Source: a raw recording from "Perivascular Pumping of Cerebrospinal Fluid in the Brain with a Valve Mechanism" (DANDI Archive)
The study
The authors image penetrating branches of the middle cerebral artery by two-photon microscopy in living mice, at 0 and 100 µm depth, with whisker air puffs to engage neurovascular coupling. They ask whether and how arterial wall motion could move cerebrospinal fluid along the spaces around these vessels.

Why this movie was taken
It is one of a series of repeated recordings across mice and two depths, not chosen for what it shows. The mouse is a male C57BL/6JRj, 104 days old. FITC dye in the blood (excitation 910 nm) makes vessel lumens bright, so bright width reports lumen diameter; the vessel wall and surrounding fluid are not labelled. One grayscale panel: the round profile near the centre is the penetrating artery in cross-section, with other vessels around it. Depth is 100 µm by session name, although the file's stock description says 0 µm. Baseline 0 to 30 s, air puffs 30 to 60 s (protocol timing), no stimulus 60 to 91 s. There are 180 frames, each averaging 30 raw frames (about 0.5 s), so heartbeat pulsation is not resolved. Contrast is fixed; motion and bleaching are uncorrected. It is a single plane, enlarged 3x, with no scale recorded; orientation may be rotated or mirrored.

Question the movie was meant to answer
Does the lumen of the penetrating artery at this depth change across baseline, whisker stimulation and the period afterwards, and if so how and when?

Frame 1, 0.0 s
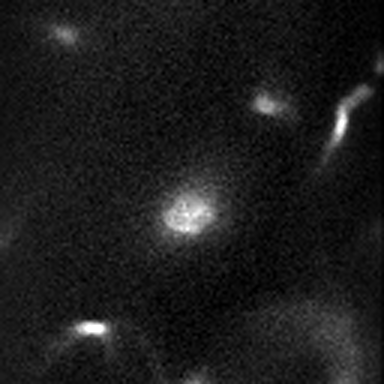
The penetrating artery carries blood from the middle cerebral artery's surface branches down into the cortex, and here it is cut across as it descends. Its wall, unlabelled and so dark, is known to consist of endothelium wrapped in ring-like smooth muscle, whose tone sets the lumen diameter. Outside lie a fluid space and astrocyte endfeet, also invisible here. In other work, active neurons and their partners release signals that hyperpolarise or relax this muscle, and endothelium can spread the relaxation along the vessel, so the artery widens within a second or two and feeds the active tissue (PMC11369082). Whisker puffs from 30 s should test this, and any wall movement could displace the surrounding cerebrospinal fluid.

At baseline the artery is open and perfused: FITC plasma fills a slightly oval lumen roughly five times as wide as the thin branching vessel nearby, which is probably a capillary. The lumen's mottling probably reflects dye-excluding red cells streaming through, blurred by averaging, plus noise. Short bright segments are neighbouring microvessels crossing the plane, and the broad hazy band is probably a larger vessel out of focus. One frame cannot show whether muscle tone is steady, so this width serves only as the starting reference.

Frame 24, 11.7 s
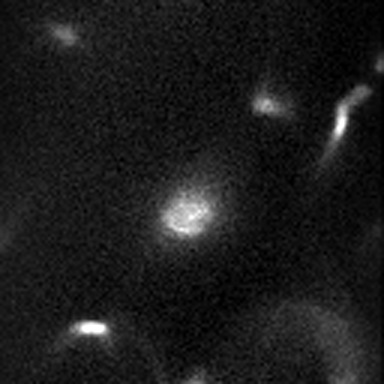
The penetrating artery holds its calibre through this stretch of baseline: its lumen is as wide and as slightly oval at 11.7 s as at the start, with only small fluctuations at its soft edge between. Smooth muscle tone is therefore probably balanced against blood pressure, with no net dilation or constriction visible. In other work, cortical arterioles often show slow vasomotion near 0.1 Hz. This interval spans about one such cycle, so a large swing should have shown, but a change of a few percent could hide in the blurred edge.

The mottling inside the lumen rearranges from frame to frame while the outline stays put, which fits moving red cells plus noise rather than a fixed structure. The brighter lower rim late in the interval may be cell-poor plasma along the wall, though a slight focus shift could also produce it. The neighbouring microvessels keep their positions and stay filled, so the tissue is stable enough for this to serve as the pre-stimulus reference.

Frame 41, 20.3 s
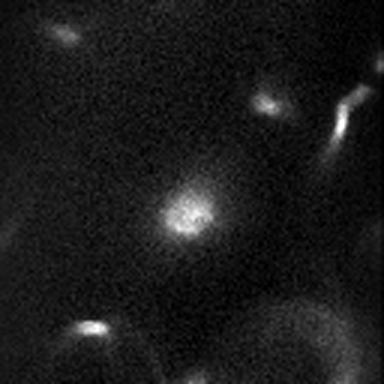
The penetrating artery still shows no net dilation or constriction. Its lumen keeps about the same width through 20.3 s, and the small changes at its edge are no larger than those between neighbouring frames. Smooth muscle is therefore probably still holding a steady tone against blood pressure. With roughly 20 s of baseline now seen, about two cycles of 0.1 Hz vasomotion would have fitted, so any such rhythm here is too small to see by eye.

By 20.3 s the lumen's upper edge is softer and looks slightly rounder, but the short microvessel below has dimmed, and the microvessel between the artery and the branching capillary has a differently shaped bright core. Changes in several vessels at once fit a slight depth shift of the tissue better than a response of the arterial wall. The bright lower rim noted at 11.7 s comes and goes, so it gives little support for a stable cell-poor plasma layer.

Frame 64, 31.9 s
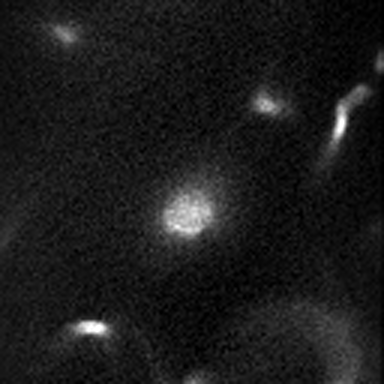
The penetrating artery reaches the end of baseline with its tone apparently unchanged, and it shows no clear dilation about 2 s after the scheduled start of the whisker puffs. Its lumen keeps its baseline calibre through 30.9 s, with a scatter of about 1%, then looks 2 to 4% wider at 31.4 and 31.9 s. That is at the edge of the flicker, so it could be either noise or the first slight relaxation of smooth muscle. In other work, arterioles in activated cortex usually begin to widen within about 1 to 2 s (PMC11369082). The muscle here may therefore be responding late or weakly, the puffs may have begun later than scheduled, or this artery may feed cortex outside the activated whisker area; the next several seconds should be more telling.

The bright lower rim has returned on the same side from 27.9 to 31.9 s, so a cell-poor plasma layer remains possible, though an oblique wall could look similar. The neighbouring microvessels stay filled and in place, so no large tissue shift is masking a response.

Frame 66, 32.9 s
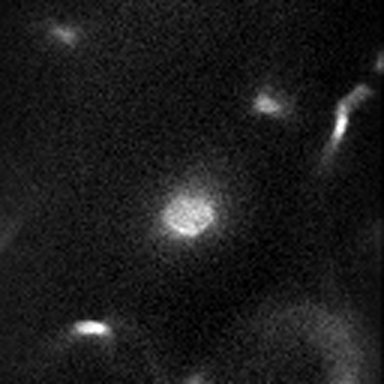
The penetrating artery probably begins to dilate at 32.9 s, about 3 s after the scheduled start of the puffs. Its FITC-filled lumen is about 6% wider than baseline, several times the usual flicker, after only about 2% at 32.4 s. Both the long and the short axis of the oval have grown, because the sides and the lower edge have moved outward while only the upper edge has not. Growth of the cross-section is what relaxing ring-like smooth muscle would allow as blood pressure pushes the wall out, and a simple flattening would not lengthen both axes. The upper edge lies in the soft haze and is the least reliable part of the outline.

The neighbouring microvessels keep their widths and positions over the same second, so sideways drift or a general brightening is unlikely. One frame is still too little to call the widening sustained. In other work, whisker-evoked dilation usually begins within 1 to 2 s (PMC11369082), so this onset is late if the puffs started exactly on schedule. The lower bright rim sharpens a little and still fits either cell-poor plasma or an obliquely cut edge.

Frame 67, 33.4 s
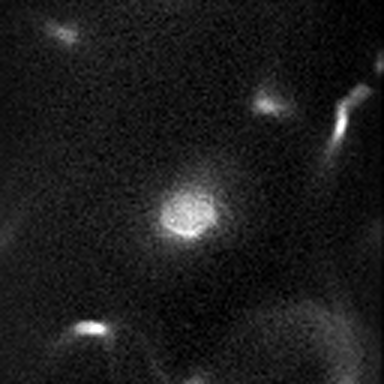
The penetrating artery is now dilating fast, about 3.4 s after the scheduled start of the puffs. In half a second its FITC-filled lumen goes from about 6% to about 13% wider than baseline: the sides, the lower edge and the upper edge all move outward. Growth in all directions is what relaxing ring-like smooth muscle would allow as blood pressure pushes the wall out, and it continues the widening that began at 32.9 s. Two successive rises, each several times the baseline flicker, make a chance fluctuation unlikely.

Tissue movement is now a weaker rival. The microvessels keep their widths, and the branching capillary and the faint vessel at the far side of the field have barely changed, whereas the artery's outline has moved on every side. A small depth shift could still add a little, because the microvessel between the artery and the branching capillary changes shape slightly. The bright lower rim sharpens as the edge moves out.

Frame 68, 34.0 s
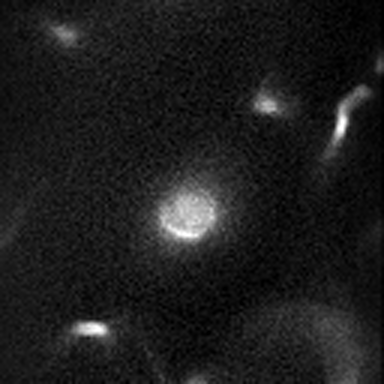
The penetrating artery keeps dilating steeply, and by 34.0 s its FITC-filled lumen is about 20% wider than baseline, up from about 13% half a second earlier. The lower edge and both sides move out most, and the upper edge, hidden in haze, moves least. Three rising frames in a row show that this is not a one-frame fluctuation. A cross-section that has gained over 40% of its area within about 1.5 s fits smooth muscle losing tone quickly while blood pressure stretches the wall.

The short microvessel below the artery moves slightly away from it, by roughly a sixth of the distance the artery's own lower edge travels. The widening wall is probably pushing tissue outward, although a small slide of the tissue could contribute. That shift is far too small to explain the growth, and the microvessels do not widen with the artery. The bright lower rim is now a longer, sharper arc that follows the edge, which fits cell-poor plasma or an obliquely cut wall and does not separate them.

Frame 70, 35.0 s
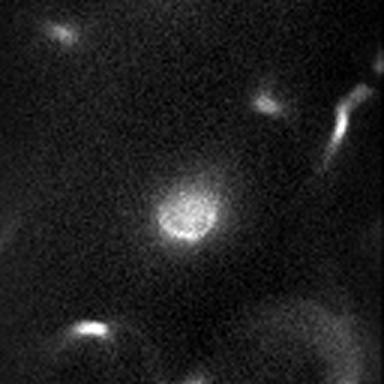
The penetrating artery is still wider at 35.0 s, about 5 s after the scheduled start of the puffs, but its dilation is levelling off. Its FITC-filled lumen gains another 2 to 3% by 34.5 s and almost nothing more by 35.0 s, when it stands a little over a fifth wider than baseline, close to half as much again in area. Relaxed smooth muscle and a stretched wall probably now balance blood pressure at this larger calibre. The rise has taken about 2 s from its start at 32.9 s.

The short microvessel below keeps the slightly displaced position it took at 34.0 s, and the microvessels do not widen, so sideways drift or a general brightening does not explain the artery's growth. The faint vessel at the far side of the field is starting to brighten, so a small depth shift is also under way, but it begins after most of the artery's widening. The bright lower arc breaks into patches by 35.0 s, so any cell-poor plasma layer is not steady, though focus could also change it.

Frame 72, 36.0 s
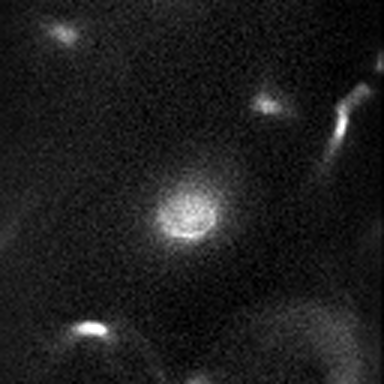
The penetrating artery has stopped dilating and is probably just beginning to narrow, about 6 s after the scheduled start of the puffs. Its FITC-filled lumen loses 2 to 3% of baseline width between 35.0 and 36.0 s but remains about a fifth wider than at baseline. The loss is small, yet it runs in the same direction over two frames, so smooth muscle may already be regaining tone although the puffs should still be running. No plateau at the maximum is visible beyond about a second.

The bright lower arc re-forms at 35.5 s and by 36.0 s is thinner, with a hazy fringe outside it. Such a fringe suggests that plasma just above or below the plane contributes, which favours an oblique lumen edge somewhat over a stable cell-poor layer. The faint vessel at the far side of the field keeps brightening while the artery no longer widens, so the small depth shift it probably reports does not follow the artery's calibre.

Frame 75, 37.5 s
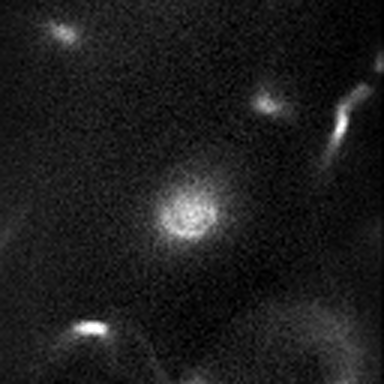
The penetrating artery is narrowing, and by 37.5 s, about 7.5 s after the scheduled start of the puffs, its FITC-filled lumen has dropped from about 20% to about 16% above baseline. The sides and the lower edge draw in over successive frames, so this is a trend and not one blurred frame. Smooth muscle is therefore probably regaining tone while the puffs should still be running. In other work on awake mice, arteriole dilation peaked within the first 5 s of a 30 s whisker stimulus but then kept growing (PMC9780254). This artery is so far doing the opposite after a similar early peak.

A small depth shift is present: the faint vessel at the far side of the field brightens and the branching capillary's visible stretch lengthens toward its tail. Both changes grow while the artery shrinks, so they do not explain its calibre. The lower rim is sharp at 36.5 s but breaks into patches by 37.5 s, so a steady plasma layer is unlikely to form it.

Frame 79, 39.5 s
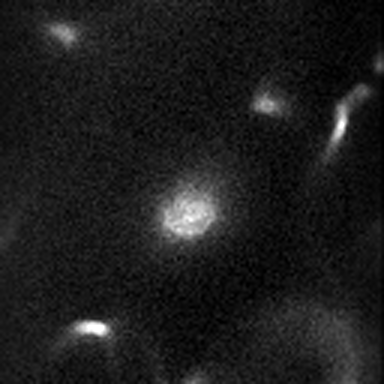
The penetrating artery continues to constrict toward its baseline calibre, although the puffs should still be running. Its FITC-filled lumen narrows in every frame from 37.5 to 39.5 s, from about 16% to about 10% above baseline, so roughly half of the dilation has been lost within 4 to 5 s of its maximum. The outline draws in on most sides. This slower, steady return after a fast rise suggests smooth muscle regaining tone after a brief relaxation.

In other work on awake mice, neuronal calcium around a penetrating arteriole peaked at whisker-stimulus onset and declined over 30 s, yet the arteriole went on dilating (PMC9780254). Fading neural drive could therefore contribute here, but the later component is missing so far. A spontaneous vasomotion cycle could also last this long, although baseline showed no swing of this size. The neighbouring microvessels keep their widths. The short one has moved most of the way back toward its place as the artery narrows, which fits tissue relaxing inward with the wall.

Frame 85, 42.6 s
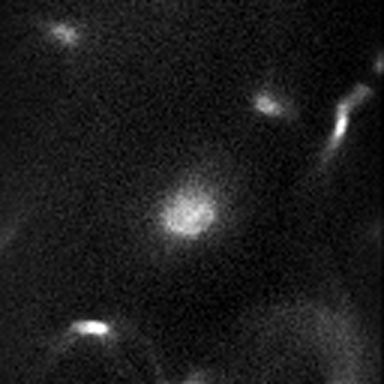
The penetrating artery is still constricting, but more slowly, and has not yet recovered its baseline calibre about 12.6 s after the scheduled start of the puffs. Its FITC-filled lumen eases from about 10% above baseline at 39.5 s to about 6% at 42.6 s. The narrowing slows as the lumen approaches its old size, as expected if smooth muscle tone and wall stretch settle gradually into balance with blood pressure. The puffs should still be running, so the dilation is fading during the stimulus. A spontaneous vasomotion cycle remains possible, and a repeat of the rise and fall without puffs would favour it.

The faint vessel at the far side of the field stays brighter than at baseline and the branching capillary's visible stretch stays shifted toward its tail until about 42 s, so the small depth shift outlasts most of the artery's response. The bright lower rim gives way to a more even mottling, which again argues against a steady plasma layer.

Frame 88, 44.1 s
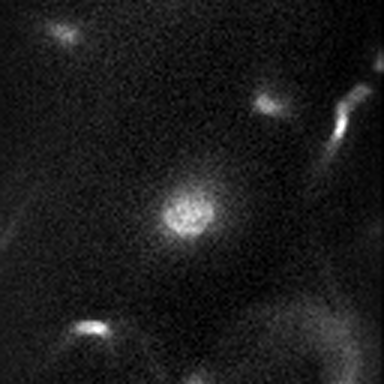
The penetrating artery is close to its baseline calibre but still slightly wide, about 14 s after the scheduled start of the puffs. Its FITC-filled lumen slips from about 6% above baseline at 42.6 s to about 4% at 44.1 s. Each step is within the frame-to-frame flicker, but the direction continues the earlier fall, so smooth muscle is probably still slowly regaining tone. Ongoing puffs are not producing a visible second dilation, which fits an early response that is fading, though it does not rule out a single spontaneous event.

By 44.1 s the lumen's upper edge has drawn in and its outline is crisper below, while the short microvessel dims and the branching capillary returns toward its earlier position. The small depth shift of the preceding seconds is therefore reversing and may add to these edge changes. The lower rim brightens briefly at 43.6 s and then fades, so it is still not a steady plasma layer.

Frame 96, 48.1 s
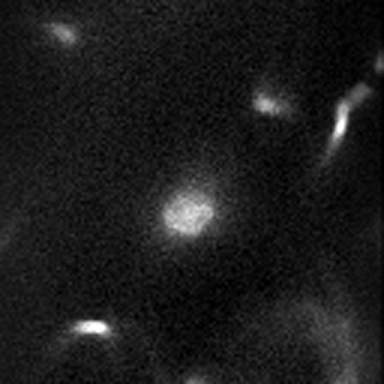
The penetrating artery has almost regained its baseline calibre by 48.1 s, about 18 s after the scheduled start of the puffs. Its FITC-filled lumen drifts from about 4% to between 2 and 3% above baseline, which is now barely beyond the flicker. Smooth muscle is therefore probably finishing a gradual recovery of tone, with most of the dilation lost over about 10 s after its maximum near 35 s.

The decline has been smooth, without any second rise. A regular 0.1 Hz vasomotion cycle that peaked near 35 s should have peaked again around 45 s, and no such widening appears. This weakens ongoing rhythmic vasomotion as the cause, though a single spontaneous event would still fit. A transient response to puff onset therefore gains support.

The lumen's upper edge fills out slightly while the microvessel beside the branching capillary becomes more diffuse, which suggests a slight depth shift, not renewed dilation.

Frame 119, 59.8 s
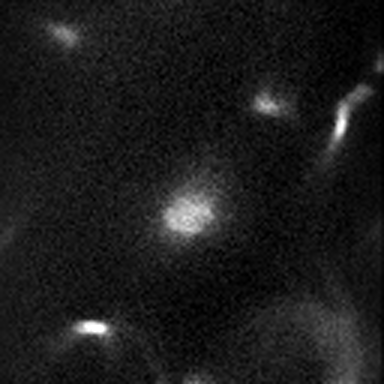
The penetrating artery completes its return to baseline by about 52 s and then stays there through the rest of the scheduled puffs, so its smooth muscle probably holds a steady tone to 59.8 s. The FITC-filled lumen averages within a fraction of a percent of its pre-stimulus width from 52 to 59.8 s, with a scatter of about 1%.

No second rise like that of 33 to 35 s is evident in the 25 s since. This further weakens regular vasomotion as its cause and favours a single transient response to puff onset, without excluding one spontaneous event. In other work on awake mice, a 30 s whisker stimulus produced a second, growing phase of dilation that depended on astrocyte calcium (PMC9780254). No such late phase is visible here, perhaps because neural drive adapted, because the brain state differed, or because this artery feeds weakly activated cortex.

The lumen's upper edge softens slightly while the neighbouring microvessels stay in place, which fits a small focus change better than constriction. The next question is whether calibre undershoots once the puffs stop.

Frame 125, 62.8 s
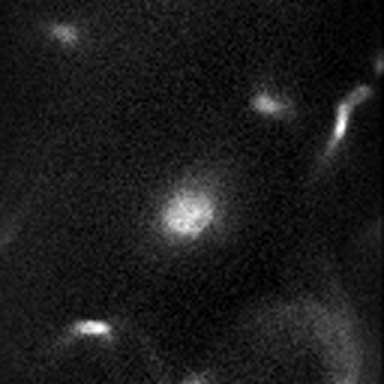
The penetrating artery shows no undershoot and no clear late dilation in the first 3 s after the scheduled end of the puffs, so its smooth muscle probably keeps the baseline tone it regained at about 52 s. Its FITC-filled lumen is within 2% of baseline from 59.8 to 62.8 s. The slight increase comes mainly from the upper edge filling out, while the branching capillary's lower tail and the neighbouring microvessel's side limb also become more distinct. A small depth shift explains this better than muscle relaxation.

In other work, an arteriole held dilated by a stimulus often takes several seconds to recover once it stops. This artery had already returned to baseline, so little change at puff offset is expected, and three seconds is too short to exclude a slow undershoot.

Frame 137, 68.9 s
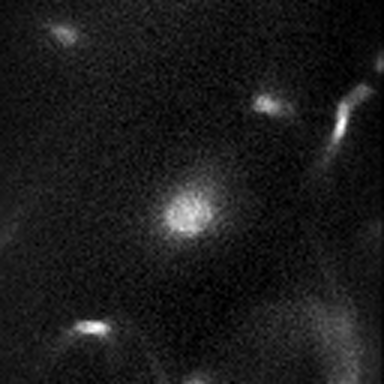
The penetrating artery shows no sustained undershoot or rebound dilation up to about 9 s after the scheduled end of the puffs, so its smooth muscle probably keeps the baseline tone it regained at about 52 s. Its FITC-filled lumen swells by at most about 3% at 63 to 65 s and is back within about 1% of baseline by 68.9 s. That small swell is mostly at the upper edge, and the lumen also brightens with it, so a focus change fits better than a response to the puffs ending.

In other work, post-stimulus undershoots can develop over several seconds, so this longer window makes a large one less likely here, while a change of a few percent stays hidden. A soft haze persists on the side of the lumen facing the microvessel beside the branching capillary. This probably comes from plasma above or below the plane in an obliquely running artery, which would explain why that edge has been the least reliable measure of calibre.

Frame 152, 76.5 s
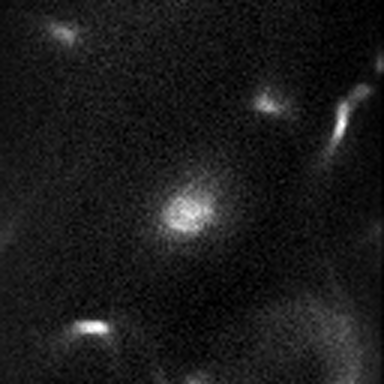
The penetrating artery keeps its baseline calibre to 76.5 s, about 16 s after the scheduled end of the puffs, with neither a sustained undershoot nor a late dilation. The FITC-filled lumen looks a little wider at 69.9 s and a little narrower by 76.5 s, about 2% either side of baseline, and averages no net change between. Smooth muscle therefore probably still balances blood pressure at a steady tone. In other work, slow vasomotion can continue without stimulation, but nothing here approaches the fifth-of-a-diameter rise of 33 to 35 s. This strengthens the case for a response to puff onset, although one trial cannot exclude a spontaneous event.

By 76.5 s the lumen's lower edge is slightly higher and its outline softer, while the microvessel beside the branching capillary dims and shows a short upward limb. The short microvessel below stays in place, so a small depth shift explains these changes better than constriction.

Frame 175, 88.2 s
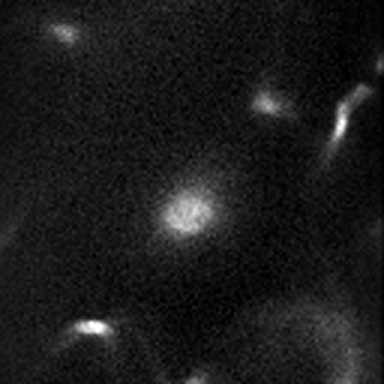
The penetrating artery keeps its baseline calibre to 88.2 s, about 28 s after the scheduled end of the puffs, so its smooth muscle probably still balances blood pressure at a steady tone. The FITC-filled lumen stays within about 2% of baseline, with no late dilation or slow undershoot. Nothing like the rise of 33 to 35 s and its return by about 52 s has recurred. This favours one response to puff onset, although one trial cannot exclude a spontaneous event.

The neighbouring microvessels have dimmed slightly and shifted a little relative to the start of the recording, which points to slow movement of the tissue through the focal plane or mild bleaching. The artery's calibre does not follow these slow changes. Depth shifts of this size therefore leave the measured lumen almost unchanged, so they seem unlikely to account for a widening of a fifth.

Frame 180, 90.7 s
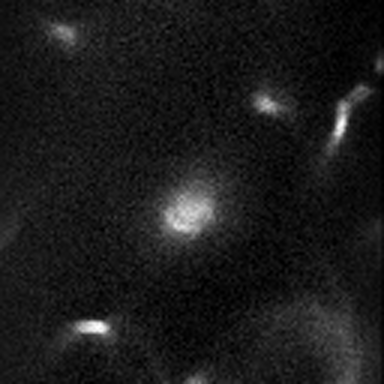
The penetrating artery ends the recording at its baseline calibre, about 31 s after the scheduled end of the puffs, so its smooth muscle probably still holds a steady tone. Its FITC-filled lumen averages within 1% of its starting reference from 88.2 to 90.7 s. The upper edge softens in the last frame, but the short microvessel also straightens and the one beside the branching capillary looks narrower, which fits a slight depth shift better than constriction.

Across the whole movie, the artery dilates once: from 32.9 s its lumen widens by a little over a fifth within about 2 s, peaks near 35 s, loses half of that by about 39.5 s and returns to baseline by about 52 s, with no late phase or undershoot. A brief relaxation after puff onset is the likeliest reading, and depth shifts are too small and too late to explain it, although a single trial cannot exclude a spontaneous event. Such a widening would push the wall outward and probably displace some surrounding fluid, but that fluid is unlabelled, so its movement is not shown.

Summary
The penetrating artery carries blood from the cortical surface into the brain. Ring-like smooth muscle in its wall, working against blood pressure, sets its calibre. In other work, signals from active neurons relax this muscle, so the vessel widens and flow rises. Here FITC in the plasma reports only the lumen, so muscle tone is inferred.

From 0 to about 32 s the artery held a steady calibre, with about 1% scatter and no visible slow vasomotion. From 32.9 s, about 3 s after the scheduled start of the puffs, its lumen widened on nearly all sides: about 6% at 32.9 s, 13% at 33.4 s, 20% at 34.0 s and a little over a fifth at 35.0 s, close to half as much again in area. It then narrowed smoothly, to about 16% above baseline at 37.5 s, 10% at 39.5 s, 6% at 42.6 s and 2 to 3% at 48.1 s, probably as muscle regained tone. It was back at baseline by about 52 s, while the puffs should still have been running. No later dilation, plateau or clear undershoot appeared to 90.7 s. Neighbouring microvessels stayed filled and kept their widths, with small shifts in position and brightness.

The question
Yes. The lumen dilated by about a fifth early in stimulation (32.9 to 35 s), then shrank back by about 52 s while puffs should have been running, with no lasting change afterwards. The 0.0 and 35.0 s frames show the widening; 39.5 and 59.8 s show the return; 59.8 and 90.7 s show no change after stimulation. A depth shift does not explain it: the far faint vessel and the branching capillary changed mostly after 34.5 s and stayed changed to about 43 s, lagging the artery, and later shifts left the lumen unaffected. A spontaneous event is also unlikely. Another 100 µm recording of the same artery (recording 2) widens by about 20% from 33.4 s and fades in the same way, and three recordings at the surface or in another mouse also begin to widen near 33 s. This timing fits neurovascular coupling. The onset is later than the 1 to 2 s usual in rodents (PMC11369082), so the puffs may have begun later than scheduled, or coupling may have been slow. Changes of 2 to 3% are hidden by the soft edge, and half-second averaging hides heartbeat pulsation. Wall thickness and fluid movement cannot be judged.

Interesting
1. The dilation faded during stimulation. In awake mice, arterioles also peaked within 5 s of a 30 s whisker stimulus but then kept widening, through a late phase that depends on astrocyte calcium (PMC9780254). That phase is missing here. Neural adaptation, brain state, weak activation of this territory, or a brief arousal response could explain this. Confidence is high that it faded, low on cause. Neuronal and astrocyte calcium imaging with recorded puff times and face or locomotion tracking would help separate these.

2. As the artery widened, the short microvessel beside it moved slightly away, by roughly a sixth of the artery's own edge movement, and largely returned as it narrowed. The same artery's other recording shows a similar shift. The wall may be pushing tissue outward, as measured in awake mice, where simulations suggest such dilations exchange fluid along the vessel (PMC7441569). A small tissue slide could contribute. Confidence is low to moderate. Labelled tissue and fluid around the artery would test it.

3. The microvessels did not widen with the artery, although changes of less than about 5% would be missed. Muscle-bearing vessels may have responded alone. Confidence is moderate for no large change, low for the cause. Faster, finer imaging of capillary diameter and red-cell speed, with a pericyte label, would test this.

4. The lumen keeps a persistent haze on its upper side, and its opposite rim becomes a sharp bright arc only as the artery dilates (33.4 to 36 s). An obliquely running artery could produce the haze. At the surface, the same artery shows a similar haze with a bright rim opposite it. Wall movement, focus or redistribution of red cells could sharpen the arc. Confidence is moderate for obliquity, low for the arc. Fast volumetric imaging with a wall label would separate these.

